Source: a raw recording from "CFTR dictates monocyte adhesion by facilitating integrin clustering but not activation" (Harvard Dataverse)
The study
The authors ask how the chloride channel CFTR, mutated in cystic fibrosis, affects monocyte adhesion and the integrins that mediate it. Flow-chamber recordings were made on three experiment days, with or without the chemokine CCL2 and with 0, 10 or 50 µM CFTR inhibitor.

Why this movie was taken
It is one of many short fields in the 'Adherence' series (an assay name, not a description of each cell), from 2022-09-14, with CCL2 and 50 µM inhibitor (compound and timing not recorded). Monocyte source is not recorded for this assay. The paper describes a chamber coated with P-selectin and ICAM-1; shear stress is unknown. Greyscale is transmitted light with DIC-like relief; nothing is fluorescently labelled, so integrins cannot be seen. Dark bands at top and bottom appear to be the channel walls. Flow runs right to left (inferred from motion). 512 x 512 px, about 0.97 µm per pixel (inferred); 30 raw frames, 0.1 s apart (inferred), 0 to 2.9 s, fixed contrast, no registration. Time since perfusion began is unknown, no addition during the movie is recorded, and cell density differs between fields. The field was not chosen for what it shows and may be uneventful.

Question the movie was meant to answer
Under flow, with CCL2 and CFTR inhibitor, which monocytes stay in place, which move, and how?

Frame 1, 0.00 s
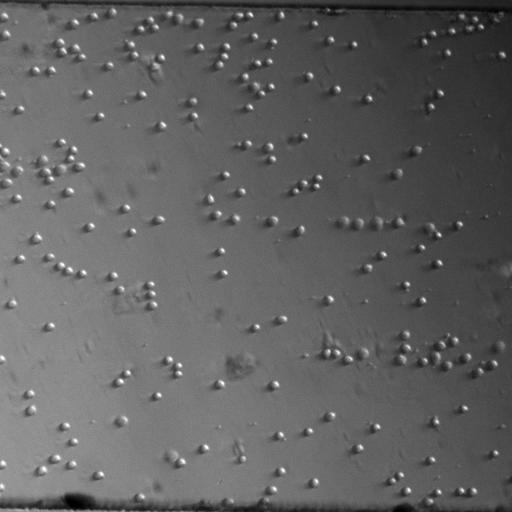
Monocytes lie scattered across a channel floor that stands in for inflamed endothelium. In the paper's description it carries P-selectin and ICAM-1. From other work, PSGL-1 on the monocyte forms brief bonds with P-selectin, and drag from the flow breaks the rear bonds as new ones form ahead, so the cell rolls. CCL2, acting through CCR2, switches integrins such as LFA-1 toward a high-affinity form, and their bonds to ICAM-1 can turn rolling into firm arrest. Here CCL2 is present while CFTR is inhibited, so the test is whether chemokine-driven arrest still holds against flow when CFTR's activity is reduced.

Well over a hundred cells are in focus near the surface, singly and in clusters or short strings. Most are round and compact, about 10 µm across, with few elongated outlines, so widespread spreading or polarization has not occurred. A minority are broader and paler, including several in a row; they may be flatter, swollen, damaged or a different cell type. The strings may reflect passing cells being captured by attached ones, though uneven coating or settling could also produce them.

Round shape does not separate arrested from rolling cells, and integrin state is invisible. Whether each cell holds its place must come from the following frames.

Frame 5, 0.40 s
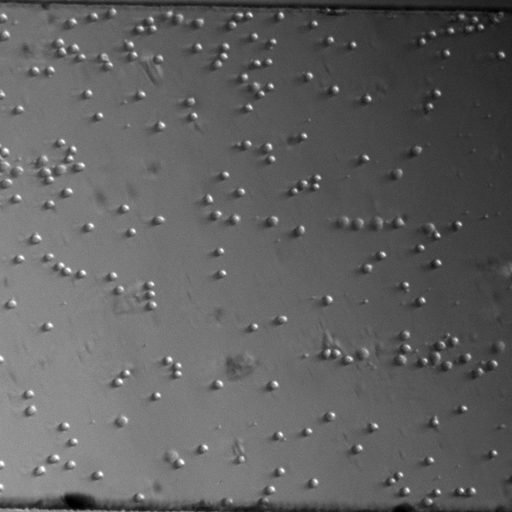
Many of the compact monocytes are creeping downstream rather than standing firm. Over 0.4 s a typical creeping cell shifts only 0.5–1 µm, or about 2 µm/s, and the fastest reach about 2.5 µm, while surface marks and roughly a third of the cells hold position, so this is not stage drift. Motion this slow means adhesive bonds are breaking and re-forming. P-selectin–PSGL-1 rolling, perhaps slowed by partly activated integrins, is the likely cause, though rotation cannot be resolved. The broad, pale cells, including those in the row, stay put; a larger contact area may help hold them, but 0.4 s is too short to call this lasting arrest.

One cell near the upper wall behaves differently. It leaves an elongated surface mark, and what is probably the same cell appears about 50 µm downstream within 0.2–0.3 s, at roughly 200 µm/s. That is a hundred times the creep, but no freely flowing cell crosses clearly enough here for comparison, so it may be fast, poorly braked rolling rather than free flow. It then stays beside an attached monocyte, which fits the earlier idea of capture by attached cells, though it may be only a brief collision.

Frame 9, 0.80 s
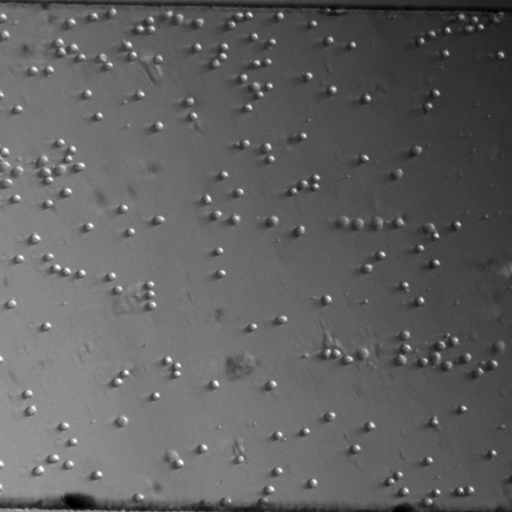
The compact monocytes keep creeping downstream, but they now clearly differ in how well their bonds hold. A typical creeping cell advances a little under 1 µm in 0.4 s, as before, while a few cover 3–4 µm, or roughly 8–10 µm/s. In the curved string of cells, one monocyte barely moves until 0.50 s, jumps about 3 µm within the next 0.1 s, part of it sideways, then slows to a creep, while its immediate downstream neighbour does not move. A pause and a jump are what one would expect if a small group of load-bearing bonds, probably P-selectin–PSGL-1, fails and new bonds catch the cell; in neutrophils rolling on P-selectin, the break of a single tether produces such a forward microjump (PMC4928115). Another monocyte travels a similar distance more evenly.

Not only the broad, pale cells stay put: several compact ones also hold, so a round shape is compatible with firm adhesion, probably through integrins. Some CCL2-driven arrest may therefore persist despite the inhibitor, though one field cannot show its effect.

The cell that stopped beside an attached monocyte near the upper wall is still there, drifting about 2 µm. That favours capture over a passing collision.

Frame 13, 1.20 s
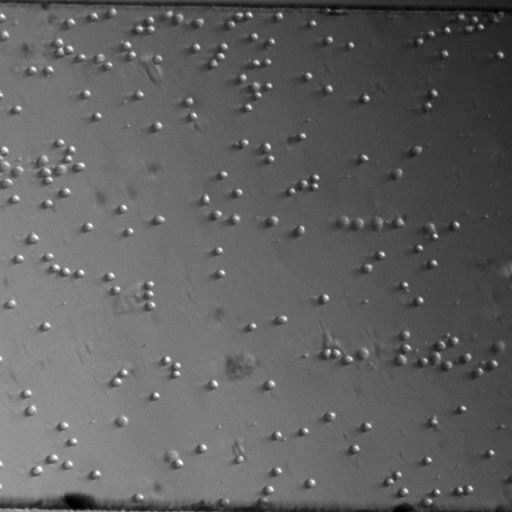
Individual bond strength, rather than flow alone, appears to set each monocyte's speed. One lone cell in the upper half of the channel moves about 4 µm downstream in 0.4 s (roughly 10 µm/s), spread over several steps instead of one jump, while a nearby compact cell barely moves. Continuous travel fits rolling, with bonds failing and being replaced quickly; the neighbour's bonds are outlasting the drag. No attached monocyte visibly detaches, so even the fast cells stay tethered.

In the upper downstream cluster, another monocyte slips about 4 µm, most of it between 0.90 and 1.10 s (roughly 20 µm/s), and runs up against a pair of cells. One of that pair holds and the other creeps 1–2 µm as the newcomer arrives. This shows one way clusters form: faster cells meet slower or arrested ones, and three cells now sit together. Whether they bind cannot yet be told.

In the crowded upstream group in the lower half, both compact and broad cells hold still. Neighbours probably shelter one another from drag, or the coating may be denser there, so this stillness need not mean stronger integrin activation.

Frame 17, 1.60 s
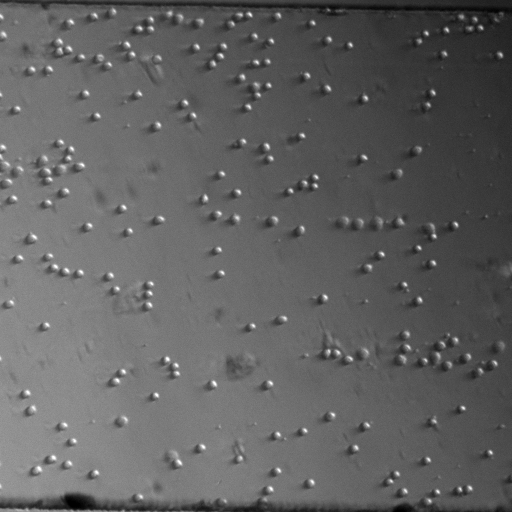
Creep and firm hold still coexist in this population, and two monocytes show a grip suddenly loosening. Near the upper wall, toward the upstream end, one cell holds until 1.40 s, then jumps about 4 µm within 0.1 s (roughly 40 µm/s) and slows again. A few load-bearing bonds probably failed together and others took the load. The jump closes most of the gap to a slower downstream cell, and they now almost touch, so clusters can tighten through unequal speeds, without proving cell–cell adhesion.

The other loosens more gradually. In the upper half of the channel, it advances only about 1 µm in the first 0.2 s, then roughly 4 µm in the next 0.2 s (near 20 µm/s), drifting about 2 µm sideways, while its close neighbour shifts less than 1 µm. Drag on the two should be similar, so bonds probably failed faster than they were replaced. The drift could be a pivot around an off-centre bond, though local flow could also deflect it. Both stay near the surface: this is slipping, not detachment.

At 1.60 s an unattached object, probably a cell, streaks past over 200 µm within one frame. Free travel is thus above 2 mm/s, about a thousand times the creep, which shows how strongly bonds brake even the slipping cells. The pale row and crowded lower group still hold.

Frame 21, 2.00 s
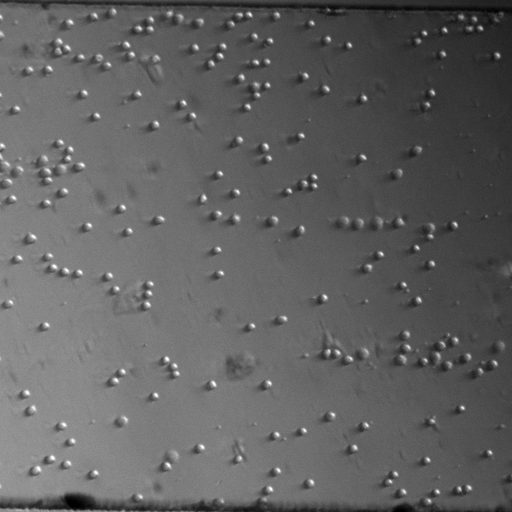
One monocyte near the lower wall loses its grip and is caught again within a few tenths of a second. It starts against the flank of a broad, pale cell, blurs at 1.70 s as it moves during the exposure, and by 1.80 s sits on that cell's downstream side. It travels about 9 µm in 0.2 s, most of it in the second 0.1 s (up to about 80 µm/s), then slows to 1–2 µm over the next 0.2 s, ending about 10 µm downstream and 3 µm sideways. A few load-bearing bonds probably failed together, and either new P-selectin bonds or a tether stopped it. It passes round the pale cell but ends slightly farther from it, so flow deflected by that cell fits at least as well as a pivot on a cell–cell contact.

The pale cell does not move, so its own attachment withstands the event. Elsewhere creeping monocytes mostly advance about 1 µm, while the pale row and lower crowded group hold.

Faint streaks between 1.70 and 1.90 s show unattached objects, probably cells, crossing the upper half at well over 2 mm/s without being caught. The slipping cell was therefore braked throughout, moving at a few per cent of that speed. The inhibitor's contribution cannot be judged here.

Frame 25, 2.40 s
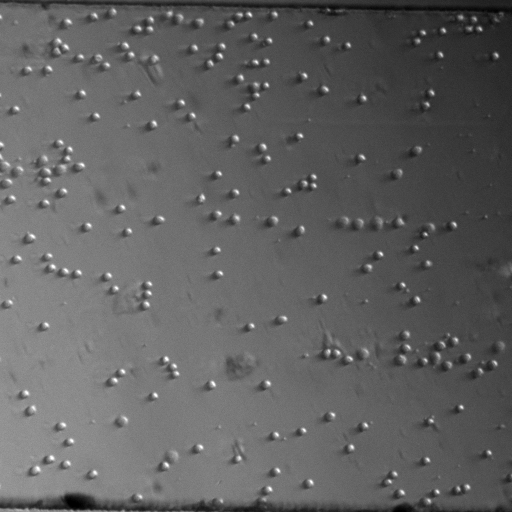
A second monocyte now slips along the flank of a broad, pale cell, much as one did near the lower wall. This small cell, just upstream of the pale row, moves about 3–4 µm downstream in 0.1 s (roughly 35 µm/s), then only about 2 µm over the next 0.3 s. It also drifts about 2 µm sideways, staying close against the pale cell, which does not move. A few bonds probably failed together and others took the load. The curved path fits a pivot around a cell–cell contact, but flow deflected by the larger cell could produce it too.

Neighbours are not required for a slip. A lone monocyte a little farther from the upper wall than from the lower half's crowded group jumps about 3 µm between 2.30 and 2.40 s after creeping, and stays on the surface. Another in the upper half covers about 4 µm in smaller steps, consistent with slow rolling.

The monocyte recaught earlier near the lower wall has since crept only about 2 µm, so its new attachment is holding, and the pale row and lower crowded group hold. An unattached cell enters from upstream at 2.30 s and by 2.40 s has crossed about 200 µm, or 2 mm/s, with no sign of capture. Brief slips therefore still end in renewed attachment; what the inhibitor contributes remains unresolved.

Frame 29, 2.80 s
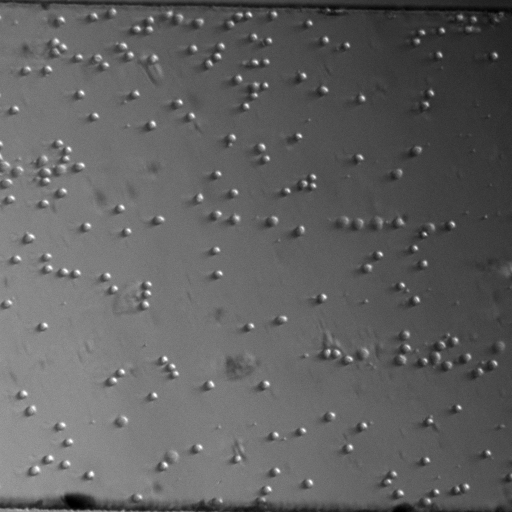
A monocyte breaks completely free. In the cluster at the upstream end of the upper wall, a cell touching a pale neighbour has scarcely moved so far; at 2.80 s its image fades and a streak runs from its place about 75 µm downstream. Its last load-bearing bonds probably failed within that one exposure and none replaced them. The neighbour stays, so their contact did not hold it.

Elsewhere slips still end in re-catches. A lone monocyte near the upper wall moves about 6 µm downstream and 2–3 µm toward the wall, evenly over 0.2 s (roughly 30 µm/s), then nearly stops. No cell touches it, so sideways drift does not require a pivot on a neighbour. One monocyte in the curved string advances about 3 µm in steps and pulls away from its upstream neighbour, while a nearby trio creeps 1–2 µm together.

At 2.50 s the unattached cell crossing at about 2 mm/s bends some 5 µm aside around an attached monocyte and continues uncaught. Deflection alone can therefore curve a path, which weakens the case for pivots.

Both monocytes that slipped around pale cells now move only about 1 µm, and the pale row and lower crowded group hold. This field contains stable attachment, creep, slips and now release, but it alone cannot isolate CFTR's contribution.

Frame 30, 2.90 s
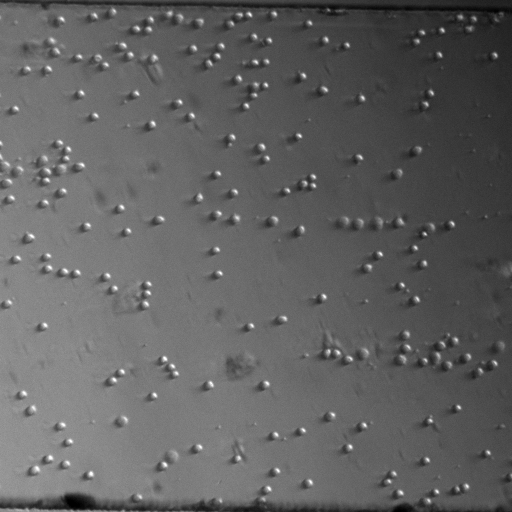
A second monocyte appears to lose its hold within 0.1 s of the first release, this time leaving companions in the trio near the downstream end of the upper wall. At 2.80 s three compact cells touch there. One frame later only two remain distinct: one has moved about 4 µm downstream, and a gap has opened between it and the other.

Which cell left is uncertain, because one may have slid into another's place, but a faint image remains where the upstream member sat, as if it let go partway through the exposure. A diffuse patch 20–30 µm downstream, not there a frame earlier, is probably the departing cell blurred by fast motion, at over 200 µm/s. Perhaps its last bonds failed together and it pushed a neighbour as it passed. Contact does not guarantee cohesion.

The cell released from the upstream cluster is certain: its place is empty, its pale neighbour is unmoved, and its streak now covers a further 130 µm in one frame, about 1.3 mm/s. That is close to free travel and hundreds of times the creep, so bonds no longer brake it.

Most other monocytes move less than 1 µm, and the pale row and lower crowded group hold. The movie ends too soon to show whether either released cell is recaptured, and CFTR's role stays unresolved.

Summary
Monocytes resist flow through adhesive bonds. From other work, brief P-selectin–PSGL-1 bonds support rolling, and chemokine-activated integrins bind ICAM-1 and turn rolling into arrest; loss of CFTR is reported to impair integrin clustering, not activation (PMC13685610). Here CCL2 is present with CFTR inhibited. From 0 to 2.9 s the population stays largely attached, but unevenly. About 70% of tracked cells creep downstream, typically at 2 µm/s and up to about 5 µm/s, while broad, pale cells and several compact ones do not move measurably. Creep is broken by slips of 20–80 µm/s that end within tenths of a second: near the upper wall at 1.4–1.5 s, near the lower wall at 1.6–1.8 s, beside the pale row at 2.0–2.1 s, and near the upper wall at 2.4–2.6 s. A few load-bearing bonds probably fail together, then others take the load. Before 0.4 s, one cell probably leaves a surface mark, travels about 50 µm at roughly 200 µm/s and stops beside an attached monocyte, where it remains, creeping. Unattached cells cross at about 2 mm/s or more (1.6–2.6 s) and none is caught. At 2.8 s one monocyte breaks free of a cluster near the upper wall and leaves at about 1.3 mm/s; at 2.9 s another appears to leave a trio. Most cells stay round, without obvious spreading.

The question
Largely answered for this field. Comparing 0.00 with 2.90 s, about three in ten tracked cells hold, chiefly the lower crowded group, the pale row and its line of neighbours, plus scattered compact cells. The rest mostly move 3–10 µm, some steadily and some by slips (compare 0.80, 1.60 and 2.40 s). Creeping attachment is far commoner than release. True rolling is not proven, because rotation is unresolved, and 2.9 s is too short to establish lasting arrest. Integrin state is invisible. In single fields from the same day, measured the same way, 87% of cells hold with CCL2 alone, 29% here and 23% in a second field with CCL2 and inhibitor, and only 3–5% without CCL2, with or without inhibitor. This suggests CCL2 drives arrest and the inhibitor removes much of it, but one CCL2-only field, differing cell densities and unknown donors leave it provisional.

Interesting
First, holding cells lie mainly in a few patches or lines along the flow: all the tracked members of the crowded lower group hold. Local coating, mutual shelter or cell type could explain this. The broadest, palest cells all seem to hold, but across the population holders are only slightly larger, so size is a weak predictor. Map the coating and compare size with displacement across fields, with viability and CD14 staining.

Second, two small cells slip around pale neighbours. Cell–cell tethers could act as pivots: the one beside the pale row keeps a constant distance from its neighbour. But the one near the lower wall ends farther away, and a free cell at 2.5 s bends about 5 µm around an attached monocyte, so deflected flow is a real alternative. Block PSGL-1 or L-selectin, and compare with inert beads passing fixed cells.

Third, clusters gain and lose partners: one probable capture before 0.4 s, one slipping cell joining a pair near 1.1 s, one clear loss at 2.8 s and one probable loss at 2.9 s. Clusters might recruit cells without binding them firmly. The joining and the 2.8 s loss are clear; rates cannot be judged from so few. Longer, faster recordings with labelled cells could measure residence times beside cells versus bare surface.

